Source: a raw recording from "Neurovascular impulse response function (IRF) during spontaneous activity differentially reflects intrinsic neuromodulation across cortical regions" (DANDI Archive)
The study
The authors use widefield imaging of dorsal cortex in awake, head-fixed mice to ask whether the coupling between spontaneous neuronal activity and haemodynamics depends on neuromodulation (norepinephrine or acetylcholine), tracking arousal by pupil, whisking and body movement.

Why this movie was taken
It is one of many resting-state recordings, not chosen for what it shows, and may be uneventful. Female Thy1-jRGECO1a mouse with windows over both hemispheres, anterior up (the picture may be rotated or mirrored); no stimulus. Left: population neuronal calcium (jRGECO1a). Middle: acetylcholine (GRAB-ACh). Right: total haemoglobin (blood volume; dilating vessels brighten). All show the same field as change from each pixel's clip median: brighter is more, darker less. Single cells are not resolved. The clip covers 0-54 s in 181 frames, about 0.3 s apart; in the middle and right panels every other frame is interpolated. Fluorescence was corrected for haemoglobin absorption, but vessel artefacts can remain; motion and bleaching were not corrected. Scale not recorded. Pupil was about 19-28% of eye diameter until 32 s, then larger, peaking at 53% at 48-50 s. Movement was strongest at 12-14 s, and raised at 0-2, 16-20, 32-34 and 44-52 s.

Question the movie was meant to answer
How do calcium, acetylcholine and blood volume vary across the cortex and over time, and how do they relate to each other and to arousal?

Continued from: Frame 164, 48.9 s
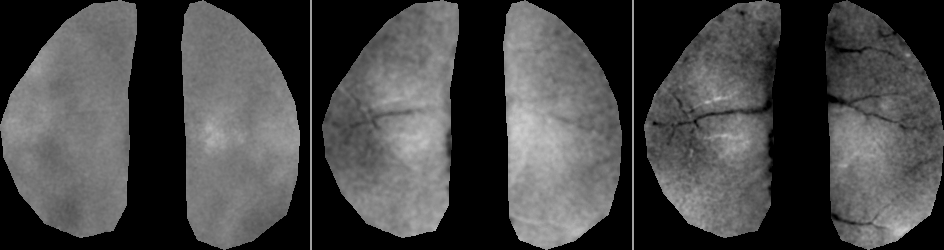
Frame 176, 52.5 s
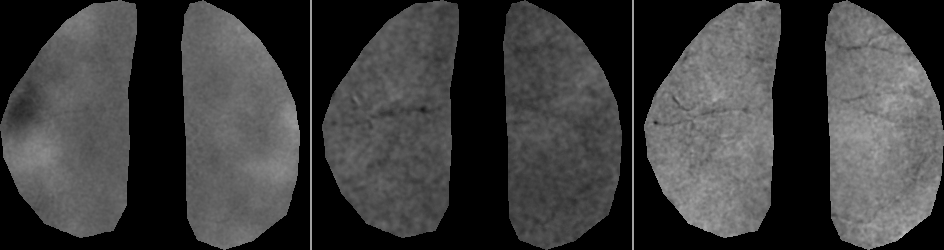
Cholinergic tone drains from the dorsal cortex as the arousal peak passes. GRAB-ACh falls in both hemispheres by 49.2 s, then swings weakly around baseline and is slightly low by 52.2 s while movement declines. Blood falls by about 1 µM at the first drop; imperfect correction could supply under half of that drop, so slowed release is likely.

Near peak pupil, at 49.2 s, blood leaves the cortex abruptly: midline veins, anterior tissue and then all regions darken, and most refill by 49.8 s. Transverse vessels empty again at 51.6 s and recover by 52.2 s. Such fast, whole-width, reversible losses fit venous emptying by pressure better than arteriolar constriction. Focal hyperaemia fades slowly beneath them into evenly raised tissue.

Pyramidal activity returns to regional swings. The medial islands flicker at 50.1-50.4 s and again at 51.6 s on both sides, at about 2-3%, the latter with the second venous loss. One lateral population fires at 50.7 s and becomes an active arc around a quieter core by 51.3 s, resembling 30.0-30.9 s and strengthening the case for outward spread, though separate bursts remain possible. By 52.5 s deep lateral silence borders an active patch with a weaker mirror partner.

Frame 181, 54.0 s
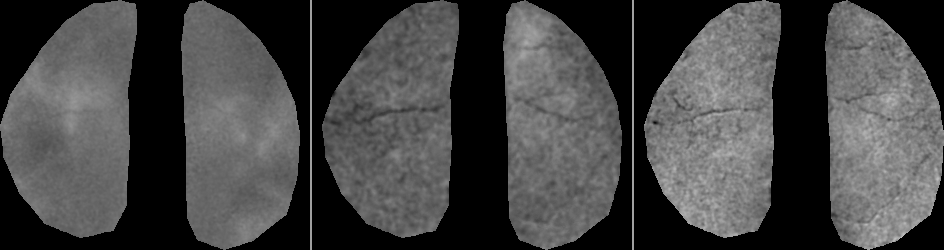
Cholinergic tone rebounds while movement is declining but still above its usual level, so my picture of acetylcholine simply draining after the arousal peak was too simple. GRAB-ACh reaches its low at 52.8 s, climbs by 53.4 s, most strongly anteromedially in one hemisphere, and partly subsides there by 54.0 s. A brief basal forebrain volley is plausible, but medial vessels brighten in GRAB-ACh while showing dark and light edges in the blood signal, and the opposite lateral tissue is low in both, so displacement or imperfect correction probably contributes.

Pyramidal activity again quiets as acetylcholine rises. At the low, posterolateral populations fire together in both hemispheres while posteromedial cortex falls silent; by 53.4 s only small patches remain, and by 54.0 s weak central activity. The pairing recurs, though cause remains unproven.

Tissue blood volume dips at 53.4 s by about 0.4 µM over both hemispheres and recovers by 54.0 s, too briefly for ordinary neurovascular constriction and similar in form to the earlier venous losses, though smaller. Filling from the posterolateral burst, if any, would be only just beginning.

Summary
Thy1 pyramidal neurons, cholinergic axons and cortical vessels ran on different timescales. Pyramidal calcium formed patchy, often mirrored swings lasting tenths of a second to about a second, probably aligned by callosal or thalamic input, with bilateral lateral bursts at 10.5 s, right after a wide silence, at 21.9-23.7 s and at 42.3 s. A medial central population discharged on both sides, more strongly in one, at 13.2, 32.7, 33.9 and 34.8 s and for about 3 s from 44.4 s, usually within a cortex-wide calcium rise. GRAB-ACh rose and fell across both hemispheres within seconds, in quiet as well as around movement (0.6, 12-13, 33-35, 45-48 s), fitting shared basal forebrain release. Blood combined local filling about a second after local firing with whole-cortex swings. Large midline veins emptied abruptly and repeatedly (6.0, 16.2, 18.6, 34.8, 40.2, 44.4, 49.2, 51.6 s), mostly as medial calcium and acetylcholine rose.

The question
Partly answered. Calcium varied most between regions and acetylcholine least. Whole-cortex calcium and acetylcholine rose together (r = 0.74), though at 18.6 s calcium surged while acetylcholine was lowest. Over 2 s averages acetylcholine followed whisking closely (r = 0.83), movement less (0.68) and pupil least (0.56), as expected if it rises with facial movement and leads the pupil [PMC13251989]. Outside the larger bouts calcium was somewhat more even when acetylcholine was high (r = -0.43), but not over the whole clip (-0.09), and recordings from two other mice disagreed. Blood followed local calcium by about 0.9 s once the whole-cortex mean was removed (r = 0.42 before the long discharge; at most about 0.16 expected by chance), as it did in three comparison recordings. The whole-cortex means were almost unrelated, within ±0.2, partly because venous losses coincided with neuronal activation. Separate local and global components are known from mouse visual cortex [PMC4922613]. The movie cannot show cause, separate norepinephrine, or fix lags below 0.6 s: every other acetylcholine and blood frame is interpolated, calcium and blood peaks are clipped, and residual haemoglobin adds roughly 0.7% GRAB-ACh per µM at vessels.

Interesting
1. The same medial islands discharged repeatedly with movement. Another mouse of this dataset showed a matching bilateral medial focus for over 2 s as its pupil widened and it moved, so a normal limb or trunk sensorimotor circuit looks likelier than an abnormal discharge. Aberrant events in some GCaMP6 lines are brief and nearly always symmetric [PMC5604087]. Recurrence is certain; cause is only moderately likely. Electrocorticography with limb video and EMG would decide.

2. Hyperaemia built up with firing. A simple response peaking about 1 s after calcium, fitted to the brief volleys, predicted a 1.3 µM filling for the long discharge, against 1.5 µM seen. No threshold or arousal boost is needed, though brief responses (0.3-0.7 µM) were near the noise and calcium was clipped. Confidence is moderate, from one long event. Optogenetic drive of graded duration, at matched pupil size, could test this.

3. Large midline veins lost blood with arousal-like events, even when movement was only mildly raised (40.2 s). The vessels usually darkened across their width rather than as paired edges, so real emptying is likely, although the brain also shifted at 3.0 and 13.2 s. The same vessels behaved similarly in another recording of this mouse, and draining veins lose blood early in locomotion in other mice [PMC11931294]. Pressure changes and active constriction remain open. Two-photon vessel diameter and flow, with respiration, abdominal EMG and intracranial pressure, would separate them.

